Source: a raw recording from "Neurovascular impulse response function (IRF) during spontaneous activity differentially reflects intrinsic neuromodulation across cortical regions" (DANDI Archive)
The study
The authors use widefield imaging through cranial windows in awake, head-fixed mice to ask whether the coupling between spontaneous neuronal activity and haemodynamics depends on neuromodulation (norepinephrine, acetylcholine) and arousal.

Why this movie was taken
It is one of many resting-state recordings, not chosen for what it shows, and may be uneventful. Female Thy1-jRGECO1a mouse with a GRAB-ACh sensor; no stimulus. Both hemispheres of dorsal cortex, anterior up (may be rotated or mirrored); black is outside the exposed cortex. Left: neuronal calcium (jRGECO1a, -5.2 to +15.4% dF/F). Middle: acetylcholine (GRAB-ACh, -3.4 to +7.5%). Right: total haemoglobin, i.e. blood volume (-2.8 to +3.2 uM). Brighter is more, relative to each pixel's clip median, so constant structure is removed. 181 frames, 0-54 s, 0.3 s apart; in the middle and right panels every second frame is interpolated. Fluorescence was corrected for haemoglobin absorption, but vessel artefacts can remain; motion and bleaching were not corrected for this clip. Single cells are not resolved; scale not recorded. Recorded separately: pupil 21-33% of eye diameter until 48 s, then 36-40%; body movement highest at 46-50 s, with smaller peaks near 4-6, 28-30 and 36-38 s.

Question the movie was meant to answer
How do calcium, acetylcholine and blood volume vary over the cortex at rest, and how do they relate to each other and to arousal?

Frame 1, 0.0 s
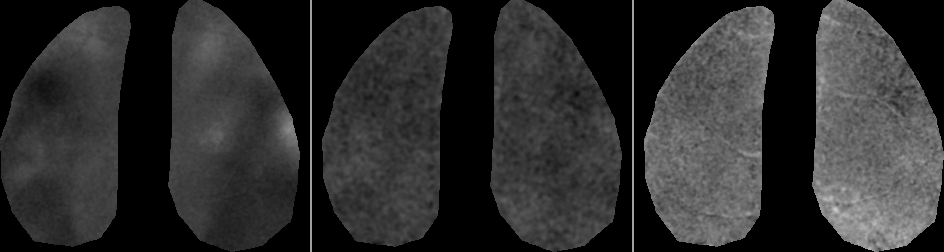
The dorsal cortex of this awake mouse couples three systems. Excitatory pyramidal neurons carry jRGECO1a under the Thy1 promoter, so the calcium signal reports their pooled local spiking and dendritic and axonal activity. Basal forebrain cholinergic neurons send axons throughout the cortex, and GRAB-ACh reports the acetylcholine they release, which in other work rises with pupil dilation and movement. Pial and penetrating arterioles dilate about a second after local activity, through signals from neurons and probably astrocytes, and total haemoglobin follows the resulting blood volume. Neuromodulators can also act on vessels directly, so the recording asks whether blood volume follows local neurons, brain-wide arousal, or both.

At this moment the mouse is probably in fairly quiet wakefulness: its pupil, about 30% of eye diameter, is modest but above the recording's median of 24%, so arousal is not at its lowest. Pyramidal activity is modest and patchy: frontal cortex is slightly raised in both hemispheres, while one hemisphere has a stronger focus at its lateral edge, probably somatosensory cortex, and a weaker one more medially. Acetylcholine is about 1% below its median, with no clear regional pattern above the noise. Blood volume is also near its median, slightly higher in posterior cortex of the hemisphere with the lateral focus, but not matching the calcium patches. One frame cannot reveal the delayed vascular response.

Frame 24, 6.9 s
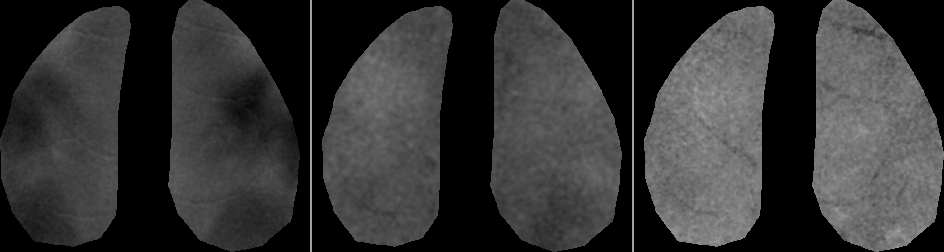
Pyramidal networks pass through brief, changing states, while acetylcholine rises and falls in two more widespread pulses. Calcium foci appear in lateral cortex, then near 2.4 and 5.4 s in matching sensorimotor areas of both hemispheres, probably joined by callosal or shared thalamic drive; by 6.9 s lateral and posterior patches in both have gone quiet.

Acetylcholine climbs by 1.2-2.4 s, is low by 4.8 s, and peaks again at 5.4 s, most strongly in medial frontal cortex of one hemisphere, before falling back. The second pulse coincides with the sensorimotor volley and falls within the small movement peak, fitting a brief burst of basal forebrain firing; the first comes with less movement, so movement is not the only correlate. Medial frontal calcium rises about 2% during the first pulse but only about 1% with the second, so frontal neurons and acetylcholine are not tightly locked.

Blood volume swings across the whole cortex instead of reproducing the calcium foci: it climbs from about 0.8 uM below median at 0.6 s to 0.7 uM above at 1.8 s, drops as far again at 5.4 s and is back above median by 6.0 s. Swings completed in about half a second are fast for arterioles alone, so brain motion probably contributes; pial vessels turn from bright to dark by 5.7 s, and vessel traces also contaminate the acetylcholine signal.

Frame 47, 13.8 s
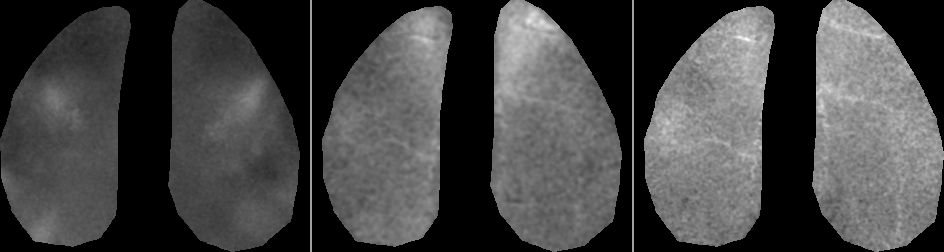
Acetylcholine release pulses, falls and then surges across cortex, while central sensorimotor cortex fires three brief bilateral volleys. The volleys appear at 7.5, 9.0 and 13.5 s, each within 0.3 s, and fade within the next few tenths of a second. Between them anterolateral foci appear in both hemispheres at 10.5 and 11.4 s, and strong lateral foci, probably somatosensory, at 12.6 s.

Acetylcholine pulses in medial frontal cortex at 9.0 and 10.8 s, is low at 10.2 s and again at 12.6 s, and by 13.8 s is raised almost everywhere, most strongly in medial frontal cortex of both hemispheres. The 9.0 and 13.8 s pulses accompany central volleys, the 10.8 s one does not. A burst of basal forebrain firing probably drives the surge. The pupil is small and no movement peak is listed, but body movement at 12-14 s averages about 13 mV, over twice the recording's median, so small movements may go with it. Medial frontal pyramidal activity stays low beneath the surge.

Blood volume mostly shifts globally and without a fixed relation to acetylcholine: it is low at 9.0 and 10.8 s while frontal acetylcholine is high, yet rises with it at 13.8 s. A lateral rise in one hemisphere at 13.2-13.8 s lies near the focus of about a second earlier, tentatively suggesting local neurovascular coupling, though its counterpart shows no clear match.

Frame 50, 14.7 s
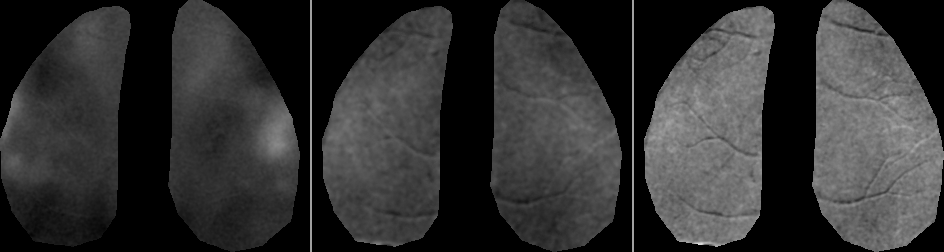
The acetylcholine surge ends quickly, while pyramidal activity moves to other areas and changes shape. Medial frontal acetylcholine falls first, its peak largely gone by 14.4 s, and by 14.7 s most cortex is back near its median; a slight excess remains laterally. Cholinergic axons probably stopped firing together while acetylcholinesterase cleared the transmitter. Sensor unbinding should also slow the signal's decay, so motion or imperfect haemoglobin correction may steepen this fall; interpolation also blurs its timing.

The central calcium foci shrink at 14.1 s, mainly to a small spot in one hemisphere, and fade by 14.4 s. At 14.7 s a strong focus appears in that hemisphere's lateral cortex, probably somatosensory, with weaker lateral patches opposite. Medial frontal calcium rises slightly just as acetylcholine falls, so the two do not simply track each other.

Tissue blood volume changes little, and the earlier lateral patch weakens. Pial vessels darken almost together, more like motion than narrowing alone; the new calcium focus is too recent to judge its vascular response.

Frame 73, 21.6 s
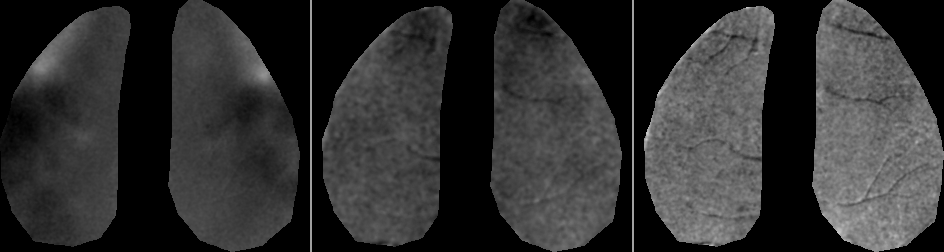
Pyramidal networks swing between widespread quiet phases, a strong volley and focal activity, alike in both hemispheres. The lateral foci give way to sensorimotor patches at 15.9 s after a first broad dip; by 17.1 s frontal and lateral calcium has collapsed in both hemispheres, while posterior cortex is spared. Shared withdrawal of thalamic or callosal excitation probably causes this, perhaps a down-state-like pause. At 17.7 s central sensorimotor cortex then fires the strongest bilateral volley so far, about 5% on both sides, perhaps as a rebound from the pause, and is mostly off by 18.0 s. At 21.6 s paired foci appear in anterolateral cortex, possibly orofacial motor areas, beside quieter lateral cortex.

Acetylcholine peaks in medial frontal cortex at 16.2 s and, less strongly, at 18.0 s, each time more in one hemisphere. The first pulse precedes the collapse and has no central volley; the second follows the volley. It falls below median by 19.2 s, recovers, and is low again frontally at 21.6 s. The pupil is small and no movement peak is listed, though movement at 16-20 s averages about 12 mV, twice the recording's median.

Blood volume rises modestly and broadly by 16.8 s, before the calcium collapse, and is back near median by 18.0 s, so it does not follow local activity instant by instant. A global vascular oscillation could explain this; vessels brighten too, though motion may contribute. No clear central rise follows the 17.7 s volley.

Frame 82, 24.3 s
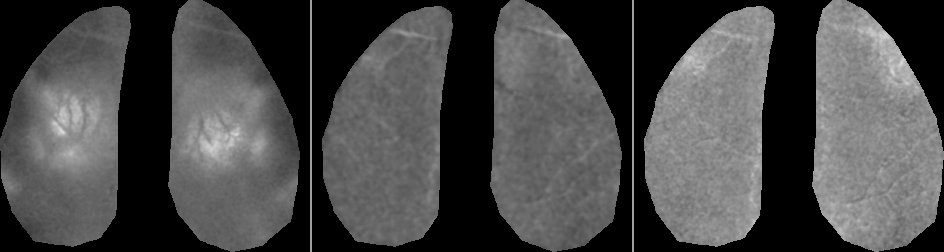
Blood vessels now appear to answer local neuronal activity, giving this recording's clearest evidence so far for neurovascular coupling. Pyramidal neurons in anterolateral cortex of both hemispheres stay active through 22.2 s, then quieten. Blood volume rises over the same areas from about 22.5 s, peaks near 22.8-23.4 s and fades by 24.3 s. That roughly one-second lag and bilateral match fit activity-driven arteriolar dilation, with the brightened frontal pial vessels perhaps carrying part of it.

Calcium is low across most cortex at 23.4 s, with small lateral foci by 24.0 s. Within the next 0.3 s, central sensorimotor cortex, probably limb areas, activates strongly in both hemispheres, suggesting a shared thalamic or callosal volley. Vessels there appear as dark branches because they carry no indicator and shadow the glowing tissue. Blood volume has not yet responded there.

Medial frontal acetylcholine pulses at 22.8 s and dips by 24.0 s, with no matching calcium rise. Its anterolateral excess at 23.4 s mirrors blood volume, so residual haemoglobin contamination is plausible.

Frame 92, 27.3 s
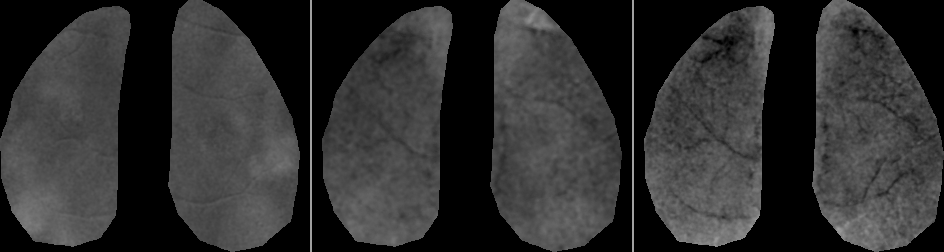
Central sensorimotor cortex fires a second, longer bilateral volley, and this time blood volume moves against it. The first volley is largely gone by 24.9 s, and pyramidal activity stays near or just above median through 25.8 s. At 26.1 s the same paired areas switch on within 0.3 s, peak near 8% at 26.4 s, weaken at 26.7 s and are mostly off by 27.0 s, leaving weak posterolateral foci. This recurrence suggests repeated shared thalamic or callosal drive.

Acetylcholine pulses in medial frontal cortex at 24.6 s and again, about equally, at 26.4 s, each time as a central volley is under way and more strongly in one hemisphere; it is near median between them and largely falls by 27.3 s. Motor or arousal drive probably recruits both systems. Optical crosstalk cannot easily produce it: in this kind of two-colour imaging jRGECO1a gives about 3-9% of the light in the acetylcholine channel (PMC11177117), and frontal calcium rises only 2-3%.

Blood volume is briefly raised everywhere at 24.6 s, too early and too widespread to be a local answer, and shows no clear central excess one to two seconds after the first volley. It then drops nearly everywhere by 26.4 s, about 1.2 uM below median, deepest in pial vessels and beside the midline, and partly recovers, staying low frontally. Arousal-linked constriction, perhaps noradrenergic, is possible, but paired bright and dark vessel edges beforehand indicate brain motion, which could exaggerate the drop.

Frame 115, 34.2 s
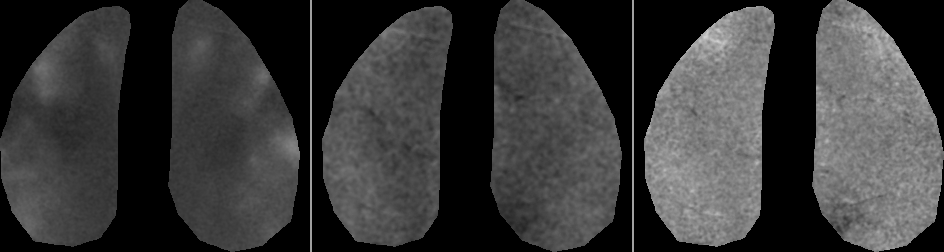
Acetylcholine pulses with the listed 28-30 s movement peak and then surges again without one, while blood volume climbs out of its lowest level so far. Medial frontal acetylcholine peaks at 28.2 and 29.4 s, more so in one hemisphere, and falls below median by 33.0 s, lowest frontally. At 33.6 s it jumps about 3.6% above median there, then is back near median by 34.2 s. Movement at 32-34 s is modest, the pupil is small and no central volley occurs, so this is the clearest sign yet of a cholinergic burst that neither movement nor pyramidal firing predicts.

Central sensorimotor cortex fires weak bilateral volleys at 28.2 and 29.4 s. At 29.7 s one hemisphere keeps a strong oblique band with only weak spots opposite, and the same territory is unusually quiet by 30.6 s. Anterolateral cortex is quiet on both sides at 33.0 s, then paired anterolateral foci appear at 33.9 s, joined by medial frontal foci at 34.2 s.

Blood volume falls to about 1.7 uM below median across both hemispheres at 28.2 s, nearly recovers by 28.8 s, drops again at 29.4 s and returns to median at 30.0 s. Jumps this abrupt suggest motion as much as vessel calibre, and the small rise at 31.8 s, about 0.4 uM, is no larger than ordinary swings, so it is weak evidence for delayed arousal-linked dilation. A faint rise near the sensorimotor band at 30.0-30.6 s hints at local coupling.

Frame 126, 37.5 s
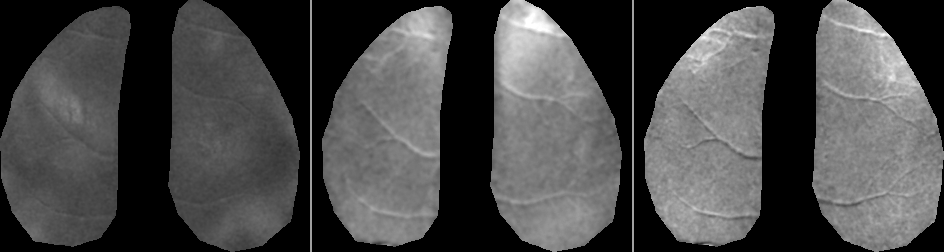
Anterolateral cortex repeats the coupling sequence seen at 22-24 s, and then a movement-linked acetylcholine surge arrives with a central volley. Paired anterolateral pyramidal foci persist, though unevenly, from 34.2 to 36.0 s while lateral cortex behind them goes quiet on both sides. Blood volume first falls broadly through 35.4 s, then rises over the same anterolateral areas at 36.0-36.9 s and weakens by 37.5 s. This second delayed, bilateral match strengthens the case for local arteriolar dilation.

At 36.9-37.2 s central sensorimotor cortex fires another bilateral volley of about 5%, perhaps limb-related given the listed 36-38 s movement peak, over a general rise that reaches about 3% in medial frontal cortex. By 37.5 s only one hemisphere keeps an oblique band; its vascular response cannot yet be judged.

Acetylcholine is lowest frontally at 34.8 s, partly recovers by 36.0 s, then surges from 37.2 s, strongest in medial frontal cortex of one hemisphere. It rises as the volley fires but keeps climbing while medial frontal calcium falls back, so basal forebrain firing probably drives it, under the same arousal or motor drive as the volley. The vessels' dark-to-bright reversal suggests brain motion, and the anterolateral acetylcholine excess at 36.0-36.3 s may be haemoglobin contamination.

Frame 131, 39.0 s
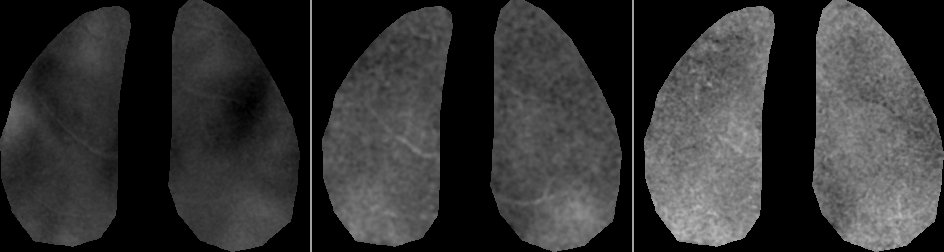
Pyramidal networks fire another bilateral volley and then fall silent as the movement-linked acetylcholine surge collapses. At 37.8 s central sensorimotor cortex activates strongly on both sides; most of this is gone by 38.1 s, leaving posterior foci. By 38.7-39.0 s calcium drops well below median in anterolateral and sensorimotor cortex, deepest in one hemisphere, while a lateral focus persists in the other and medial frontal cortex stays relatively spared. Recurrent inhibition or lost thalamic drive could produce this pause.

Acetylcholine peaks frontally at 37.8 s and falls below median there by 39.0 s, probably as basal forebrain firing ends. A posterior excess outlasts it, most clearly in one hemisphere. It overlaps earlier posterior calcium, suggesting local release, though optical crosstalk is possible.

Blood volume rises broadly and about equally in both hemispheres, to roughly 0.9 uM at 38.4 s, then returns to median by 39.0 s. Central and posterior cortex rise slightly more than the rest and lateral cortex least, which fits weak coupling to the central and posterior firing, but most of the rise is shared. It comes about 0.6 s after the acetylcholine and movement peak, so an arousal-linked component is possible; large vessels brighten sharply just after clear brain motion, so motion may also contribute.

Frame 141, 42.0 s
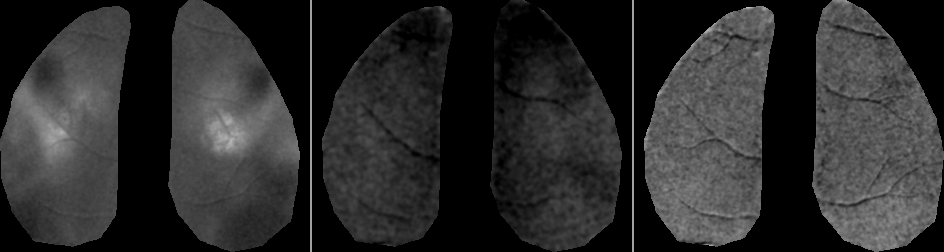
Pyramidal networks reach their deepest pause so far and leave it with two bilateral volleys in central sensorimotor cortex, while acetylcholine falls to a deep trough. At 39.3 s calcium is about 4% below median over both hemispheres, lowest in central and posterior cortex; a dip this brief and wide suggests a shared loss of excitation, though correction error could deepen it. Paired central foci, with anterolateral spots, appear within 0.3 s at 39.9 s and are mostly gone by 40.5 s. Lateral and then oblique anterolateral activity follows, before a stronger central volley at 42.0 s. Anterolateral patches are now quiet on both sides beside it, perhaps through lateral inhibition or separate thalamic drive.

Acetylcholine drops frontally at 39.6 s, pulses there at 40.2 s just after the first volley, then falls across cortex by 42.0 s, lowest frontally. Strong pyramidal firing therefore does not require high acetylcholine; basal forebrain output has probably waned.

Blood volume is near median at 39.6 s, rises only about 0.3 uM at 40.2-40.8 s, and declines by 42.0 s. This is within its ordinary swings, so it is not good evidence for arousal-linked dilation. Central cortex stands about 0.2 uM above the rest at 40.8 s, about a second after the first volley, which would fit a weak local response. Motion or imperfect haemoglobin correction may darken vessels in both signals at 42.0 s.

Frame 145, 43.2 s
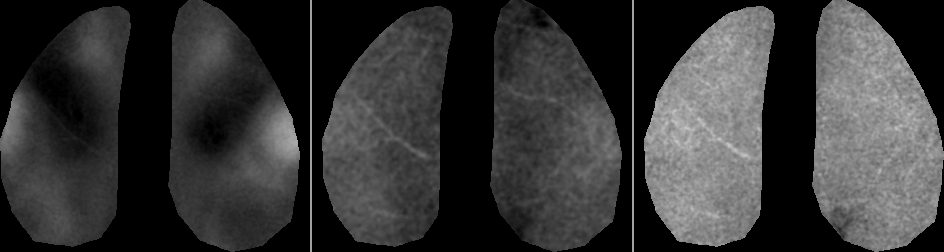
Pyramidal firing swings from central sensorimotor cortex to lateral cortex, and the area that just fired becomes deeply quiet. The central volley is mostly gone by 42.3 s, and calcium is low nearly everywhere by 42.6 s. Lateral foci then grow to a strong bilateral pair at 43.2 s, probably somatosensory, beside a silent oblique band from anterolateral to central cortex. Medial frontal cortex is slightly raised. Recurrent inhibition or withdrawn thalamic drive could silence the band while separate input excites its neighbour.

Acetylcholine partly recovers from its trough, more in lateral and posterior cortex than frontally, unlike the earlier frontal surges. Its lateral excess lies near the calcium foci, so local release, optical crosstalk or haemoglobin contamination are all possible.

Blood volume rises broadly from 42.3-42.6 s, more in one hemisphere, and stays high over the silenced band. The timing fits delayed dilation after the volley, but the spread argues against purely local coupling. Vessels reverse from dark to bright in both signals, so motion may contribute.

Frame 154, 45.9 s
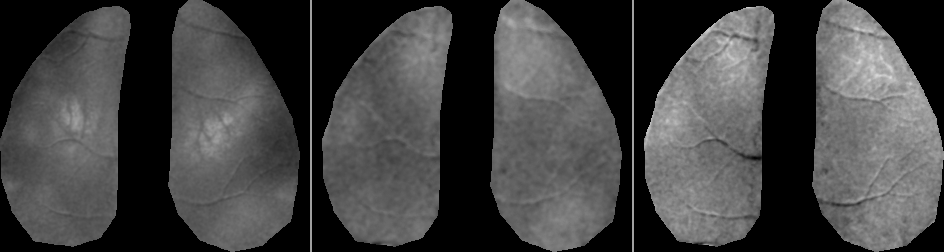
Medial frontal cortex now appears to show delayed neurovascular coupling, and then an acetylcholine surge begins as the mouse nears its largest listed movement. Medial frontal pyramidal activity is raised relative to the rest of cortex on both sides at 43.2 and 44.4 s; blood volume there begins to exceed its surroundings by 44.4 s, is clear bilaterally by 45.0 s and persists through 45.9 s. Lateral blood volume is also raised at 44.4 s, about 1.2 s after the paired lateral foci. Both fit local arteriolar dilation, yet central cortex shows no matching rise after its 43.8 s volley, so coupling still looks region-dependent.

That volley reactivates the territory silenced at 43.2 s and is mostly gone by 44.1 s. Calcium then stays low over most cortex through 45.6 s, apart from anterolateral foci at 45.3 s, much stronger in one hemisphere, before the paired central areas, probably limb cortex, fire again at 45.9 s over a broader rise.

Acetylcholine is low frontally through 44.4-45.0 s even as the 43.8 s volley fires, then surges by 45.9 s, strongest in medial frontal cortex of one hemisphere, probably through basal forebrain firing. The frontal blood volume rise starts first, so this surge cannot have triggered it. Sharp vessel edges suggest motion.

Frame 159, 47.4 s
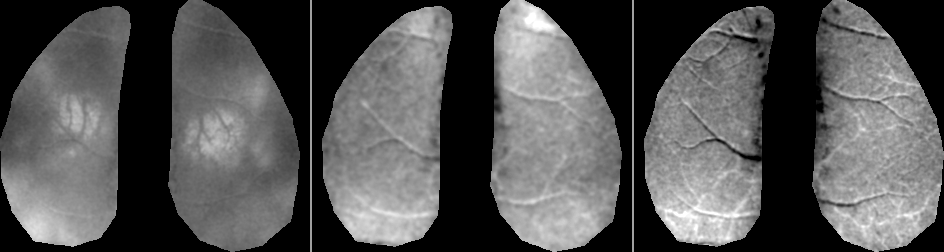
Pyramidal networks in central sensorimotor cortex fire in bursts as movement peaks, while acetylcholine goes from a frontal pulse to a cortex-wide rise. The paired central areas, probably limb cortex, stay active through 46.2 s, fade by 46.5 s, fall nearly silent at 46.8 s and fire again from 47.1 s. Limb sensory feedback and motor drive probably sustain them. Posterolateral calcium, possibly visual cortex, rises by 46.5 s, more in one hemisphere, and again at 47.4 s.

Medial frontal acetylcholine peaks at 46.2 s, together with the central volley, and has fallen by about half at 46.8 s. By 47.4 s it is raised across both hemispheres, including posteriorly, suggesting broader basal forebrain recruitment as the listed movement peaks and the pupil, averaging 33% at 46-48 s after 24% before, begins to enlarge.

Blood volume rises over anterolateral cortex of one hemisphere by 46.2 s, about a second after that side's focus, and broadly by 46.8 s, then falls frontally while staying high posteriorly. The anterolateral and posterior rises fit delayed coupling to local firing, but central cortex again lacks a distinct rise. Dark patches beside the midline and reversed vessel edges appear in both blood volume and acetylcholine, so brain motion weakens the vascular reading.

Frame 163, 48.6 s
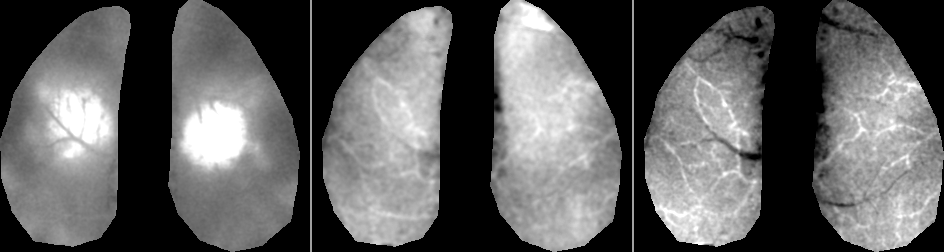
Pyramidal networks in central sensorimotor cortex shift from brief volleys to sustained, growing activation as listed movement peaks and the pupil keeps enlarging. The paired areas, probably limb cortex, strengthen through 48.6 s on both sides to about 14%, and calcium exceeds the display range in part of each, more widely in one hemisphere, so the true peak is hidden. Continued motor drive and limb feedback probably keep these neurons firing while jRGECO1a signal accumulates. A small lateral satellite grows until 48.3 s, then weakens; posterolateral calcium subsides.

Acetylcholine stays high in frontal cortex, especially in one hemisphere, and roughly doubles in central cortex of both hemispheres, from about 3% at 47.4 s to 5% at 48.6 s, fitting prolonged basal forebrain firing with arousal. Crosstalk from the strong calcium signal, some 3-9% of the light in this channel (PMC11177117), could add only part of this.

Fine pial branches over and around the central areas fill with blood by 48.3-48.6 s, about 1.2-1.5 s after this firing began. Arteriolar dilation probably explains this, giving central cortex its first strong vascular response, but branches brighten posteriorly too, so arousal may contribute. Frontal blood volume remains low. The same branches appear in the acetylcholine signal, indicating residual haemoglobin contamination or motion.

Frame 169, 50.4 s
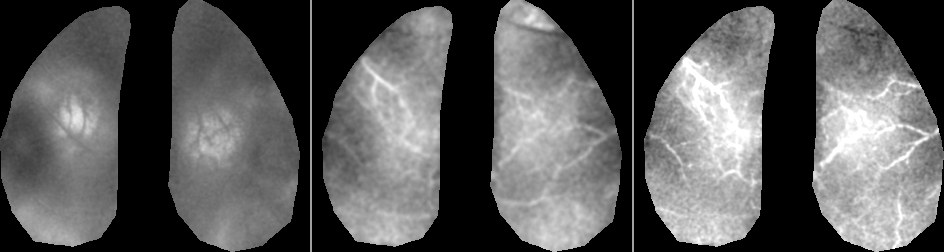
Central sensorimotor cortex now gives the recording's strongest neurovascular response. Its paired pyramidal populations weaken briefly, more in one hemisphere, then fire together again at 49.5 s and fall by half, to about 7%, by 50.4 s. Blood volume rises over these same areas by 49.2 s, peaks near 49.8 s at about 3 uM and stays raised as calcium falls. The lag of roughly one to two seconds behind the strong firing, the bilateral match and the much smaller changes in lateral cortex favour local arteriolar dilation. A shared component rides on top: even frontal cortex, low at 48.6 s, fills to 1-1.5 uM above median at 49.8 s before emptying by 50.4 s, so arousal probably contributes, with motion possible. Earlier central volleys may have been too brief to drive a clear response, so this area is not simply uncoupled.

Medial frontal acetylcholine surges to about 49.8 s, strongest in one hemisphere and at the top of the display range, then falls by half by 50.4 s although the pupil remains larger. Basal forebrain firing probably drove it. Blood volume there rises and falls over the same second, however, and the central acetylcholine excess matches the dilated area, so haemoglobin contamination is likely in both places. The large midline vessels' dark-to-bright reversal may be motion.

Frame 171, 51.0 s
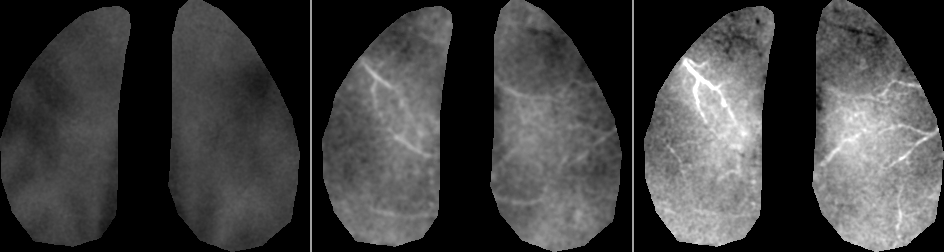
Pyramidal firing in central sensorimotor cortex stops on both sides while the vessels it probably recruited stay partly dilated. The paired foci are still clear at 50.7 s, then vanish within 0.3 s as calcium settles near its median across most cortex and dips below it anterolaterally. This simultaneous loss suggests that shared thalamic or motor drive ended, perhaps helped by recurrent inhibition. It is fast for jRGECO1a decay, so motion or correction error may steepen it.

Blood volume outlasts the firing, as expected for a slower vascular response. Fine branches over central cortex fade first, while larger pial branches stay full and a tissue rise remains, clearest in one hemisphere. Small arterioles may be recovering ahead of the larger vessels. Frontal blood volume falls further, so dilation is still regional.

Acetylcholine declines widely, lowest frontally, although the pupil stays enlarged; basal forebrain output has probably waned. Its remaining central excess and vessel traces still resemble haemoglobin contamination.

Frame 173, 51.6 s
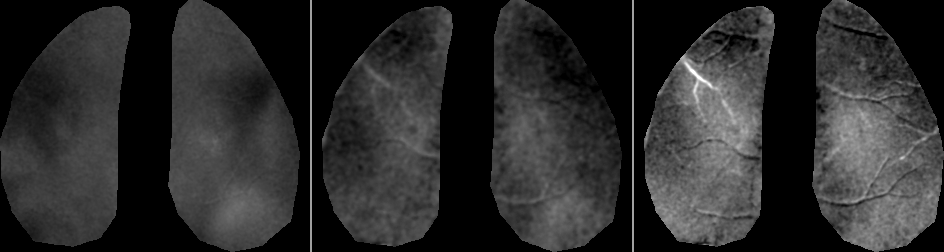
The vessels recruited by the central volleys are returning toward baseline, while pyramidal activity reappears in posterior cortex of one hemisphere. Total haemoglobin falls over central cortex on both sides, and the larger pial branches, probably arterioles, now fade too. This follows the earlier loss of the fine branches and fits relaxation after the local drive has ended. One anterolateral trunk stays full, and a weak tissue rise remains, clearest opposite that trunk. Other vessels, possibly veins, gain paired bright and dark edges, which indicates brain motion rather than a change in calibre.

Posterior calcium dips briefly along both hemispheres' edges at 51.3 s. A focus in one hemisphere, probably visual cortex, grows through 51.6 s without a clear partner, so it probably has its own thalamic or cortical input. Anterolateral cortex stays quiet on both sides.

Acetylcholine keeps falling, lowest frontally, despite the enlarged pupil. A posterior excess remains over the calcium focus, but it was present before the focus strengthened; local release or optical crosstalk could contribute.

